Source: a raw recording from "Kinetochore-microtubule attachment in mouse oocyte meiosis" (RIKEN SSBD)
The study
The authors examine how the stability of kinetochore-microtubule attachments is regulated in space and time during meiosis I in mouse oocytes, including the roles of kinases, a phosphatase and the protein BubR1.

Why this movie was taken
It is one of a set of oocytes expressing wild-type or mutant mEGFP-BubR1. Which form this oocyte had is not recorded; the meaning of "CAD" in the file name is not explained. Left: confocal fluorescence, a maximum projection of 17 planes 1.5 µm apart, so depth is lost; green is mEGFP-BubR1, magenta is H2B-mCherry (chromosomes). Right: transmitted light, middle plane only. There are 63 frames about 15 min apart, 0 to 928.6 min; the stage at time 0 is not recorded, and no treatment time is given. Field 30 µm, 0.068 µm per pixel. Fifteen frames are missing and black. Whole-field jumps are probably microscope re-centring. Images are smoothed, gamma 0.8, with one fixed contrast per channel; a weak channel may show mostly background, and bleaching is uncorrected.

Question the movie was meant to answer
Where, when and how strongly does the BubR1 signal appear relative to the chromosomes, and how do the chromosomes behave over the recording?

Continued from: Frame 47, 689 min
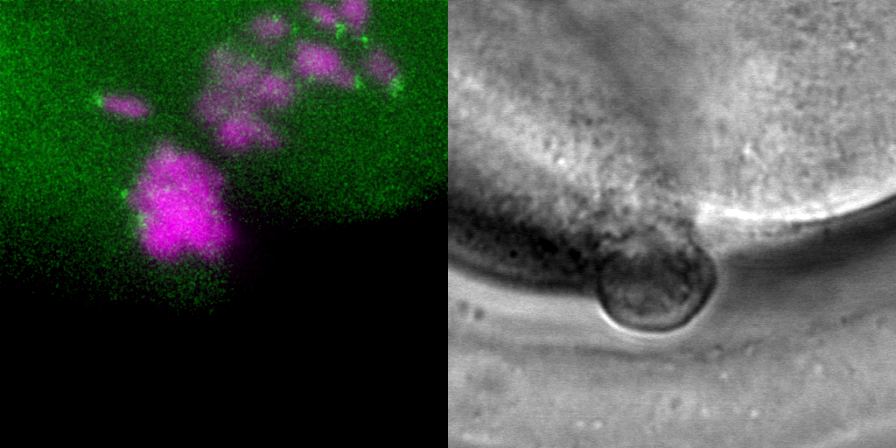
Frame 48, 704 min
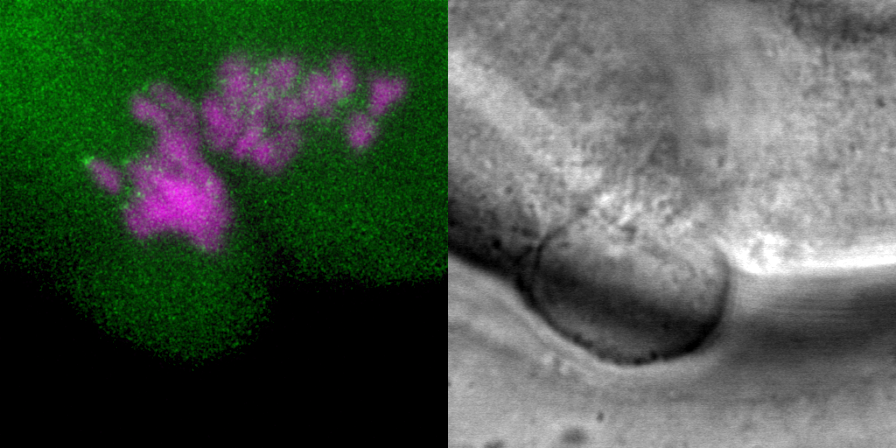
The cell edge beside the dense chromosome clump is pushing out a larger, cytoplasm-filled lobe. The protrusion widens from about 8 to 13 µm, and diffuse mEGFP-BubR1, sparse there at 689 min, now fills it. Because the haze expands in the projection too, a changed transmitted-light section alone is a weaker explanation, and my bleb comparison now looks too narrow: cytoplasm has entered. Chromatin-driven cortical actomyosin could probably cause this, but so could an unstable polar body changing shape or rotating.

The chromosomes have not clearly followed. The clump sits at the lobe's base and loosens, with an arm of chromatin reaching about 5 µm inward, while the other set lies closer together across about 13 by 7 µm. Neither forms a plate or visibly segregates, so this is not evidence of meiosis II anaphase.

The isolated dyad now lies beside the clump and keeps its BubR1-marked tip. Small BubR1 specks also dot the inner set, supporting kinetochore reloading, although many are barely above the haze.

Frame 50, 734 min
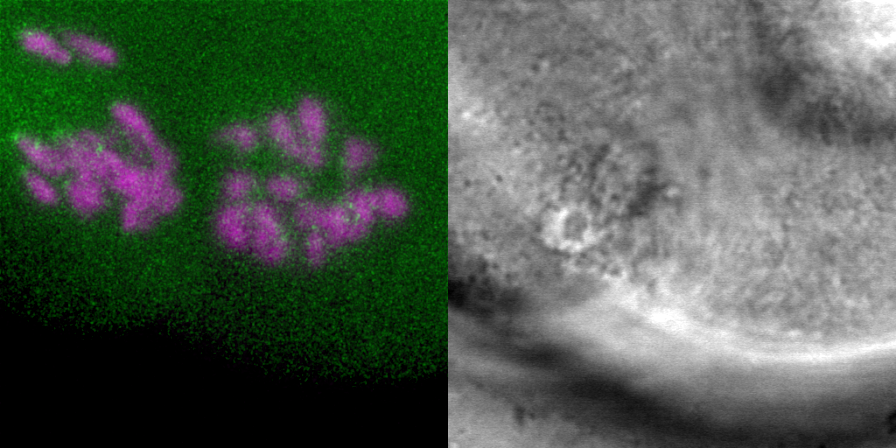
The cortical lobe is no longer distinct by 734 min: the cell edge curves smoothly in transmitted light, and the mEGFP-BubR1 haze, which spans the imaged depth, has also lost the separate bulge. A reversible actomyosin-driven protrusion could retract like this, but rotation or re-centring could equally hide it. The two chromosome sets probably still lie in separate compartments. A shallow trough of weaker haze runs between them toward the cell edge and meets a slight dent in the outline, so the two cytoplasms have not visibly merged. There is no good evidence that the polar body has been reabsorbed.

The dense clump opens into distinguishable rods across about 11 by 9 µm. The other set spreads from about 13 by 7 to 13 by 11 µm, as a loose ring around a chromatin-poor centre, perhaps with microtubules inside. Two rods, each about 3.5 µm long, lie apart from both sets, so dyads remain scattered without a metaphase II plate.

BubR1 foci persist mainly on outer tips of the loosened clump, with fainter specks on the ring. Reloading therefore looks patchy, consistent with immature attachments.

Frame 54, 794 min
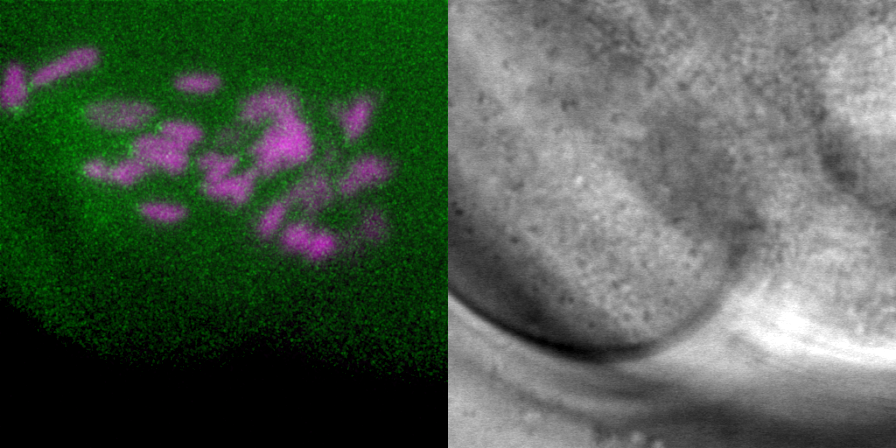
The oocyte's two chromosome sets come to overlap in projection, and neither forms a metaphase II plate. A gap of almost 3 µm remains between them at 734 min; by 749 min they touch, although the weak-haze trough between the compartments is still detectable. By 779 min single rods and small clumps lie scattered over about 20 by 12 µm. The group with the dense clump then barely moves, while the far-side group regroups by 794 min, perhaps still moved by microtubules. This independent behaviour favours two compartments rotating over each other, but mixing in shared cytoplasm cannot be excluded.

A smooth, rounded lobe more than 19 µm wide is visible again, with a cleft already starting at 749 min. This fits a polar body that persisted and has turned into the imaged plane. Chromosomes overlap the lobe and extend past its cleft, so compartment membership is unresolved.

mEGFP-BubR1 foci are clear on outer tips of one set at 749 min, but only sparse ones remain by 794 min. Kinetochore loading stays patchy, with no ordered segregation.

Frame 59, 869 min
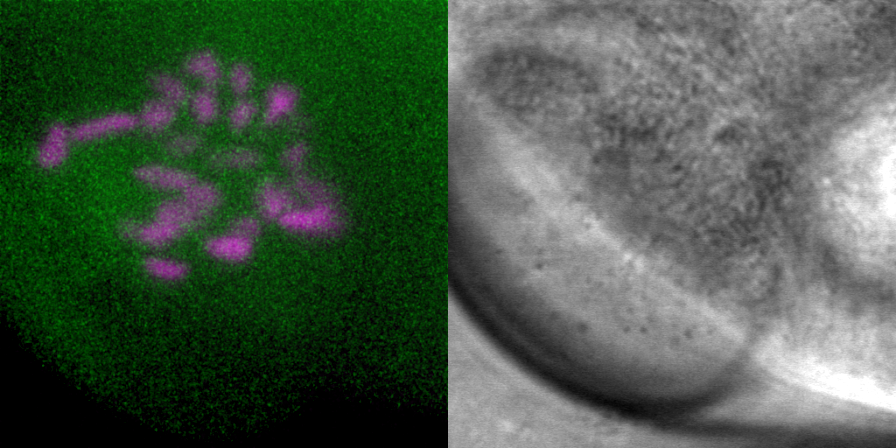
The two chromosome sets behave as independent groups, as expected if they lie in separate compartments. From 794 to 854 min one set keeps nearly the same arrangement of rods and clumps, while most dyads of the far-side group disappear, show only faint blurs at 839 min, and are gone again at 854 min. By 869 min about seven compact bodies appear beside the stable set. They are probably the other set returning to the imaged depth, rather than newly formed chromosomes, as its compartment or spindle rotates.

Several of these bodies form two short rows about 2.5 µm apart. They could be separated sister chromatids, but a tilted dyad set would look similar, so anaphase II is not shown. The stable set's dense clump also loosens after 854 min, and no plate forms.

The lobe keeps its cleft and smooth cytoplasm, supporting a persistent polar body. A few mEGFP-BubR1 specks mark the outer rods until 854 min; by 869 min kinetochore signal is barely distinguishable from haze, so release and changed depth both remain possible.

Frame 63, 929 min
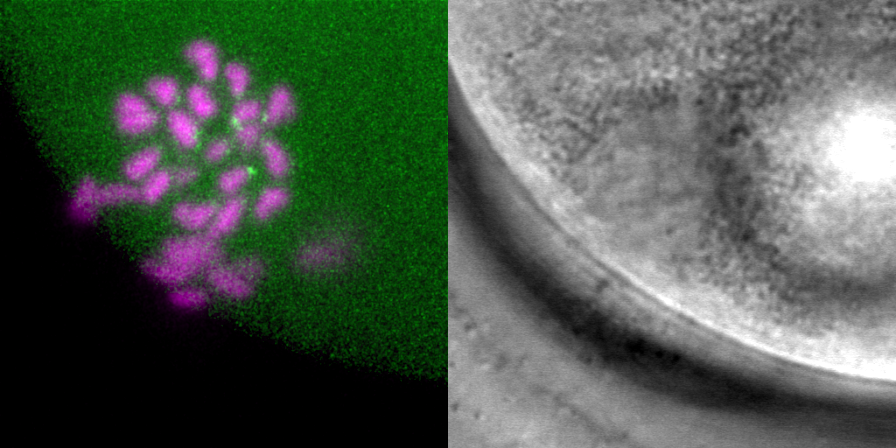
The oocyte's own dyads now form an orderly rosette, probably a rough metaphase II plate seen nearly end-on. About 18 compact bodies lie across roughly 12 by 13 µm, close to the 20 dyads expected, over a pale, granule-poor zone that could be spindle. Diffuse mEGFP-BubR1 is denser under the rosette than around it, as it was over the meiosis I spindle, which supports that reading. A faint, blurred body lies several micrometres away, perhaps an unaligned or out-of-plane chromosome. Faint chromatin already filled this area at 869 and 884 min, so much of the change is the set returning to the imaged depth. My two short rows were probably part of this rosette, not separated sister chromatids.

The other set is a blurred clump at the oocyte edge, partly outside the mEGFP-BubR1 haze. The lobe was still full of haze at 884 min; at 929 min both haze and smooth outline are gone although its chromatin remains. The polar body may have ruptured and leaked soluble BubR1, but two missing time points and changed depth or rotation leave this open.

A few sharp BubR1 foci mark the rosette, while most dyads show none. Kinetochore loading is therefore uneven, perhaps on only a few poorly attached kinetochores.

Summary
Oocyte chromosomes must attach to a spindle built without centrosomes, and attachments mature slowly. This oocyte left prophase arrest at 30–45 min: its nucleolus disassembled, mEGFP-BubR1 entered the former nucleus and the chromosomes condensed. Kinetochores loaded BubR1 by 60–75 min. The bivalents then spread around a chromatin-poor centre, probably a microtubule mass, with many kinetochores facing it (135–165 min). From 210 min some bivalents were stretched between opposite ends, and by 255 min most had gathered into a belt. Stretch increased by 374 min while BubR1 foci dimmed gradually. The belt was tightest at 404–419 min, then loosened as the spindle turned. Anaphase I began between 539 and 554 min, without a tight plate and with disorderly sets; kinetochore foci disappeared and a large polar body formed. Chromosomes stayed condensed. Faint foci returned at 629–644 min and were clear in both sets by 674 min, then faded again by 869 min. By 929 min about 18 bodies formed a rosette, probably a metaphase II plate seen end-on. Rotation and focus changes leave the polar body's fate and the accuracy of segregation unresolved. Microtubules were never labelled.

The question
The movie answers it partly. BubR1 appears at kinetochores, as foci on chromosome ends, while a diffuse pool fills the cytoplasm and is denser over the probable spindle. Foci are absent at 0–45 min, faint at 60 min, clear at 75 min and strongest at about 195–255 min. Their summed signal halves by 359–374 min and levels off at about a third of peak from 404 to 539 min. None are detectable at 554 min; weaker, patchy foci return in meiosis II. The bivalents condense, spread, stretch and congress incompletely, then separate untidily. Timing and location in meiosis I are clear; strength is approximate, because peak foci saturate and expression, bleaching and focus vary. With the BubR1 form unknown and no identified control, the movie cannot show what BubR1, or a mutation in it, does to attachment stability.

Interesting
1. Diffuse BubR1 was denser among the spread bivalents at 165–225 min, extended to both poleward sides by 255 min and turned with the spindle axis. Similar haze surrounded the polar body's chromosomes (599–644 min) and the final rosette. BubR1 may bind the spindle, or collect in its organelle-poor space. Confidence in the pattern is fairly high, in the cause low. Tubulin labelling, a soluble control protein and photoactivated BubR1 would test it.

2. Anaphase I began from staggered bivalents, with about 35 kinetochore foci still carrying BubR1 at 539 min, no dimmer than at 404 min. A sibling oocyte of unknown form also kept a steady partial load for hours, but did not divide, so this signal alone does not predict anaphase. The checkpoint may tolerate a few immature attachments (PMC3898714), or the expressed construct may disturb alignment. I am confident about poor alignment, not its cause. Known BubR1 forms compared with uninjected oocytes, Mad2 and securin reporters, and chromosome counts would separate these.

3. A cortical lobe appeared to grow and vanish (689–734 min), and a larger one was visible again by 779–794 min, but a faint trough of haze still separated the two chromosome sets meanwhile. The polar body therefore probably persisted and rotated. By 929 min its outline and BubR1 haze were gone, so it may have ruptured. Confidence is low. Whole-oocyte membrane and actin imaging, plus photobleaching across the neck, would test it.

